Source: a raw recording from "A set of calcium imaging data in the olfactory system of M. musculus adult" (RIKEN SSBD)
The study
A collection of in vivo two-photon GCaMP recordings from the adult mouse olfactory system (sensory neurons, their glomerular terminals, mitral/tufted cells), made to compare activity during nasal airflow and during odors at several dilutions.

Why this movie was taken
It is the blank (no odor, inferred from the file name) trial of a concentration series with amyl acetate and ethyl hexanoate. A living, tracheotomized mouse is imaged in the olfactory bulb: GCaMP3 in mitral/tufted cells, inferred to be dendrites in glomeruli. Artificial sniffing, one cycle per 0.6 s (inferred). No stimulus trace exists; odor trials in this series seem to start at about 55 s (inferred). Both panels show the same 473 x 24 µm strip, 0.66 µm per pixel. Top: fluorescence, lightly smoothed. Bottom: dF/F against the mean of 48-53 s (4 µm blur): black no change, red to yellow to white increase, blue to cyan decrease. 202 frames, 0.109 s apart, each the mean of 3 scans, covering 48.0-69.8 s of a 73 s recording. No motion or bleaching correction, so drift or movement can look like signal.

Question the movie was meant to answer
What does mitral/tufted calcium do over time and along the strip during artificial sniffing without odor?

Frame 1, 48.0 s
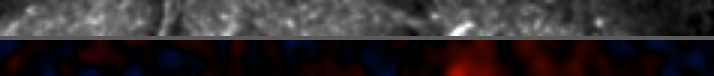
Mitral and tufted cells, the output neurons of the olfactory bulb, each send a primary dendrite into a glomerulus, where its tuft receives glutamate from the axons of sensory neurons sharing one odorant receptor. Periglomerular and short-axon cells restrain that exchange. Depolarization and spikes that spread back into the tuft open calcium channels, and GCaMP3 reports the calcium that enters, smoothed over a few hundred milliseconds. The strip probably crosses several glomeruli: finely granular, GCaMP3-filled neuropil fits packed dendritic tufts, while the narrow dark gaps could be glomerular borders or capillaries.

The tracheotomy separates breathing from nasal airflow, so the pump sets the sniff rhythm. In other work, many olfactory sensory neurons respond to airflow pressure as well as to odorants, so clean air alone may drive some glomeruli. This blank trial tests how much calcium activity arises from airflow and from the bulb's own circuitry.

At this moment most of the neuropil sits near its baseline, with only weak, patchy deviations that look like noise. One territory stands out: a short, bright process, perhaps a dendrite or part of a cell body, and the neuropil beside it carry raised calcium. This may be a sniff-locked or spontaneous event, though one frame cannot exclude tissue movement.

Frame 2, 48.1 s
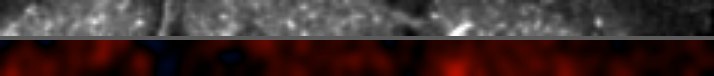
Mitral and tufted dendrites along most of the strip now show raised calcium together, whereas a frame ago the excess was largely confined to the territory around the bright process. That territory rises a little further, to about 15-18% above its mean, while central and far-end neuropil jump from near zero to about 11%. The new signal appears in patches on both sides rather than as a front spreading outward.

A near-simultaneous rise within about 0.1 s, with the process territory one frame ahead, suggests shared drive more than dendrite-to-dendrite spread. Airflow-sensitive sensory axons could deliver it: rhythmic air movement locks their activity even without odor, partly through mechanosensation [PMC7378796]. External tufted cells probably help, since in other work they amplify glomerular input. The narrow dark gap stays at or below baseline, as expected if calcium rises in dendrites.

The bright process hardly shifts sideways (about 0.1 µm), so lateral movement does not explain the rise, though a change of focus could add to it. One rise is not yet a rhythm; its return about every 0.6 s would tie it to sniffing.

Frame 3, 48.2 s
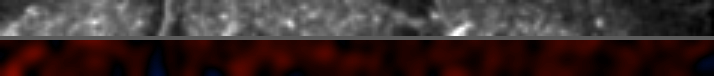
The territory around the bright process is already losing calcium: about half of its excess goes within 0.1 s, while dendrites elsewhere hold nearly the level they had just reached. It was also the first to rise, so it seems to run slightly ahead of the other territories in a shared swing. GCaMP3 at body temperature loses half its signal in roughly 0.13 s once calcium is gone [PMC4630588], so a fall this fast is compatible with calcium and does not by itself call for movement. The bright process looks narrower here, but within its usual frame-to-frame scatter; a small change of focus remains possible.

The widespread elevation fits shared sniff-driven input arriving a little later in the other glomeruli, and the dark gap still does not join it. The neuropil just across that gap is still climbing, from about 3% to 8% above its mean, while the far end and the centre have begun to slip. These offsets, about one frame each, could be glomerular latencies, but a single swing cannot establish an order.

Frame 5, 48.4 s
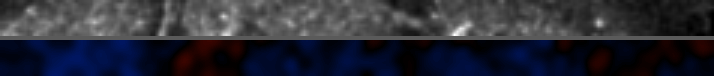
Mitral and tufted dendrites along most of the strip lose their shared calcium elevation within about 0.2 s and end 6-10% below the 48-53 s mean. The fall is staggered: the territory around the bright process and the far end have already dropped, while the neuropil just across the narrow dark gap peaked about 0.1 s ago, at roughly 10%, and is still raised. That contrast is sharp at the gap, which suggests two glomeruli with different time courses, each with its own receptor input and local inhibition. Tissue tilting at this border could produce a similar contrast.

A swing of this size and speed is within what GCaMP3 can follow, given a half-decay of about 0.13 s at body temperature [PMC4630588]. A small sniff-locked calcium cycle is therefore the simplest reading, with most of the strip now near its trough about half a cycle after the rise. Being below the mean does not by itself show inhibition, because that mean includes the peaks.

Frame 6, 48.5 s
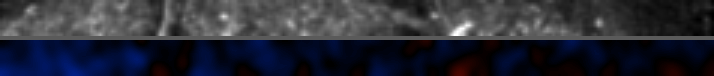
Mitral and tufted dendrites stay below their mean calcium along most of the strip, lowest (about 11%) at the far end beyond the narrow dark gap. This fits a quiet phase between sniff-driven inputs.

The neuropil just across the gap has now lost its excess, going from about 5% above to 5% below its mean within 0.1 s. It is the last territory to fall, after peaking last, so different timing in two neighbouring glomeruli remains plausible; a drop of this size is within GCaMP3's reach.

The bright process edges back to its mean and nearby neuropil begins to recover, while the far end is still at its lowest. The process territory led the previous rise, so it may be starting the next swing first, about 0.4 s after its earlier peak and therefore on the way to a crest near the inferred 0.6 s cycle. A shift back into focus could mimic this, and one recurrence cannot establish a rhythm.

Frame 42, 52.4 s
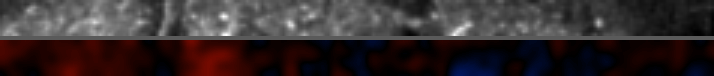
Mitral and tufted dendrites have kept cycling without changing their arrangement: calcium has risen and fallen about every 0.6 s since 48.5 s, by roughly 10% either side of the mean in most territories. The regular repetition, at the rate expected of the pump, favours sniff-locked input, although there is no airflow trace to prove it.

The stagger repeats. Neuropil near the bright process rose first and is now back at or below its mean; the far end followed about 0.1 s later, and the patch just across the narrow dark gap rose last and is now strongest, about 18% above its mean. In other work, glomeruli and their mitral and tufted cells differ in sniff timing, through receptor input and local inhibition.

That patch has also moved on its own. From about 49.7 to 50.3 s its level sank as much as 18% below its mean while neighbouring territories kept their usual swing, and it has only now climbed back above it. A slow change confined to one territory points to changing drive or inhibition in that glomerulus more than to the whole tissue shifting.

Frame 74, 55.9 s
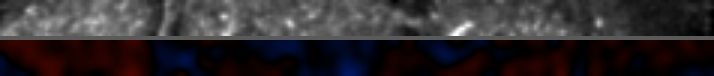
Mitral and tufted dendrites across the strip are still swinging about every 0.6 s, and most territories hold the same baseline. The patch just across the narrow dark gap is the exception: from about 52.4 to 55.5 s its average stayed some 7-14% above its earlier mean, with a crest near 25% at 54.1 s, before it returned to baseline at 55.7-55.9 s. This happened before the usual odor time, so spontaneous bulb activity or changing gain of airflow input can lift one glomerulus for seconds without odor.

We are now just past the time when odor seems to start in the other trials. No territory adds a response yet, though a delayed one could still follow.

The order among territories recurs: neuropil near the bright process falls first, the far end about 0.1 s later, and the patch last; the patch is still near baseline while the far end has already risen again. A repeated order fits glomeruli with their own sniff latencies. The process dims and brightens in step with its neuropil, as one calcium signal would; a rhythmic focus shift cannot be ruled out.

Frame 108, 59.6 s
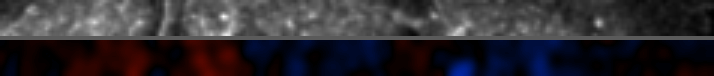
The mitral/tufted dendrites just across the narrow dark gap have gone through a strong, sustained calcium response. About 45 µm of neuropil climbs from near baseline to roughly 45% above its mean by 56.7 s, stays raised for about 2 s with sniff-spaced crests at 56.7, 57.2, 57.9 and 58.3 s, and falls back by 58.6 s. Smaller crests of about 22% at 59.1 s and 12% at 59.5 s follow. Its sharp edges and stable outline fit a single glomerulus whose dendrites share input.

Other territories change with it. Far-end neuropil averages 7-11% higher from about 56.7 to 57.9 s, the tissue at the wider dark border between centre and process rises slightly, and central neuropil sinks 5-10% below its mean. Raised and lowered territories side by side argue against bleaching or one common focus shift; lateral inhibition could lower the centre.

The response begins about 1.5 s after the inferred odor time and repeats the territorial pattern that amyl acetate 1:8100 evokes in this strip, at about 40% of the strength. Trace odor in the blank line is therefore a serious possibility, beside a spontaneous burst or an airflow change. Neuropil around the process is low in the last cycle.

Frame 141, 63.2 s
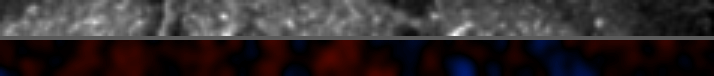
The dendrites just across the narrow dark gap are still above their mean after their strong response, now in separate sniff-spaced crests of about 12-25%, including 61.4 s and 62.6 s. At 62.6 s the patch is clearly raised, and at 62.8 s it stays up while the far end and the territory around the bright process fall below their means. It is near baseline by 63.0 s and raised again, weakly so far, at 63.2 s. Crests in nearly every cycle favour airflow-driven input of variable strength over isolated spontaneous bursts.

Elsewhere the order recurs: neuropil near the bright process recovers by 63.0 s and the far end by 63.1 s, with the process brightening in step with its neuropil.

Central neuropil, averaging 7-10% below its mean from 59.7 to 61.5 s, has returned to it by 62.7-63.2 s, and the territory around the process has partly recovered from a low near 60 s. This recovery makes steady bleaching unlikely. The same central dip and recovery accompany the amyl acetate 1:8100 response, so it may be lateral inhibition during and after the patch's response, although slow focus change remains possible.

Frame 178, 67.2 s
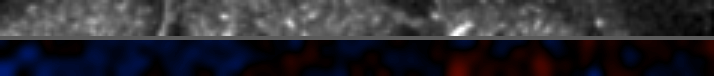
The mitral/tufted dendrites still cycle about every 0.6 s, and no new sustained response appears in this interval. The patch across the narrow dark gap first strengthened, with successive crests of about 21-27% at 63.8, 64.4 and 65.0 s, and then sank to as much as 16% below its mean at 66.0-66.5 s. It thus gained and lost calcium over a few seconds while still following the sniff rhythm, as expected if its gain or background drive changes slowly.

The far end has drifted down too, averaging about 8% below its mean in the latest cycles: its neuropil has only a weak, patchy high and then stays low for about 0.3 s. It may be getting weaker airflow drive, but slow focus change or bleaching could contribute.

The staggered order holds. Neuropil around the bright process is raised first and recovers first. The patch peaks at 66.8 s, about 0.1 s later, holds while the far end falls, and dips last. This peak comes about seven sniffs after the one at 62.6 s, in keeping with sniff-locked input and a longer latency in this glomerulus. The process brightens and dims with its neuropil at nearly constant width, which gives movement no specific support.

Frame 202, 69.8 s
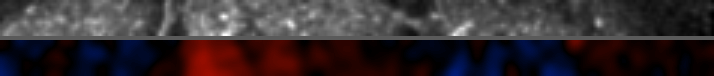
The mitral/tufted dendrites just across the narrow dark gap recover from a low spell to end the recording with two strong calcium rises one sniff apart. Their roughly 45 µm of neuropil stays mostly below its mean until about 68.4 s, with only weak crests. It reaches about 22% at 69.3 s, stays partly raised at 69.4 s while the rest of the strip falls, nears baseline at 69.5 s, and is strongly raised again, about 25%, at 69.7-69.8 s. Crests at successive sniffs favour rhythmic airflow-driven input, with a slower change in this glomerulus setting their size. Central neuropil joins the second rise more weakly by 69.7 s, at its own earlier phase, while the gap side keeps its sharp edge.

Territory around the bright process recovers by 69.6 s and is falling again at 69.8 s while the patch is still high, so the stagger persists. The far end only returns near baseline, so its weaker high phase continues, through less drive or slow focus change.

Clean air thus probably produces small, glomerulus-specific, sniff-locked calcium signals. The dip at 69.4-69.5 s is the shared trough of that cycle; the bright strand inside the narrow dark gap does not join the rhythm, which argues against a common movement or brightness artefact.

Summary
Mitral/tufted cell dendrites receive sensory input in glomeruli, and GCaMP3 reports the calcium that depolarization lets in. Over 48.0-69.8 s nearly all tufts swung by about 10% around their means every 0.60 s, for 36 cycles, in a fixed order. Neuropil near the bright process led, central neuropil followed about 0.05 s later, the far end about 0.08 s later, and the roughly 45 µm patch across the narrow dark gap about 0.13 s later. The bright strand within that gap hardly swung (about 1%).

The patch also changed slowly. It was low near 50 s, raised at 52.4-55.5 s, and reached about 45% above its mean in a sniff-rippled response from about 56.6 to 58.5 s. It stayed moderately raised until about 65.5 s, was low at 66-66.5 s and mostly at 67-68.4 s, then rose to the end. During its strongest response the far end rose by about 10%, while central neuropil averaged 5-10% below its mean until about 61.5 s.

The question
Largely answered for what happens, less for why. Without odor, dendritic calcium follows a 0.60 s rhythm nearly everywhere, with timing that steps at territory borders, and single territories add changes lasting seconds. The same order and delays appear in the four odor trials examined, before odor. Sideways shifts at the sniff rate are below 0.1 µm and the process brightens without widening, so lateral movement is not the source. Axial movement locked to the pump cannot be excluded, and no airflow trace confirms the drive. Airflow-locked sensory input fits [PMC7378796], yet elsewhere few superficial tufted cells and no mitral cells responded to slow clean-air inhalations [PMC6597857], and bulb units stayed locked to breathing after olfactory nerve block [PMC3166066].

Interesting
First, the blank may not be blank. The 2 s response begins about 1.5 s after the inferred odor time, and its map along the strip closely matches that for amyl acetate 1:8100 (correlation 0.95; 0.89 without the patch) at about 40% of its strength. Residual odor is a strong candidate; incomplete clearance has been suggested in similar work [PMC6597857]. A spontaneous event or valve-related airflow could engage the same glomeruli. Repeat blanks with and without valve switching, using clean lines and a photoionization detector.

Second, the patch peaks about 0.1 s after central neuropil beside it, with a step at their border. Its glomerulus may have a longer sniff latency, through receptor input, inhibition, or a different mix of mitral and tufted dendrites, whose sniff phases differ [PMC7378796]. Confidence is moderate to high for the lag, low for its cause. Record airflow and a calcium-insensitive red marker, then vary sniff rate.

Third, the patch's level wanders over seconds even before the odor time, here and in other trials. External tufted cell bursting, changing inhibition or basal forebrain input, which alters bulb firing for 2-35 s [PMC3778317], could do this; slow focus change could too. Confidence is low. Stop airflow, or block glutamate receptors locally, during motion-corrected imaging.

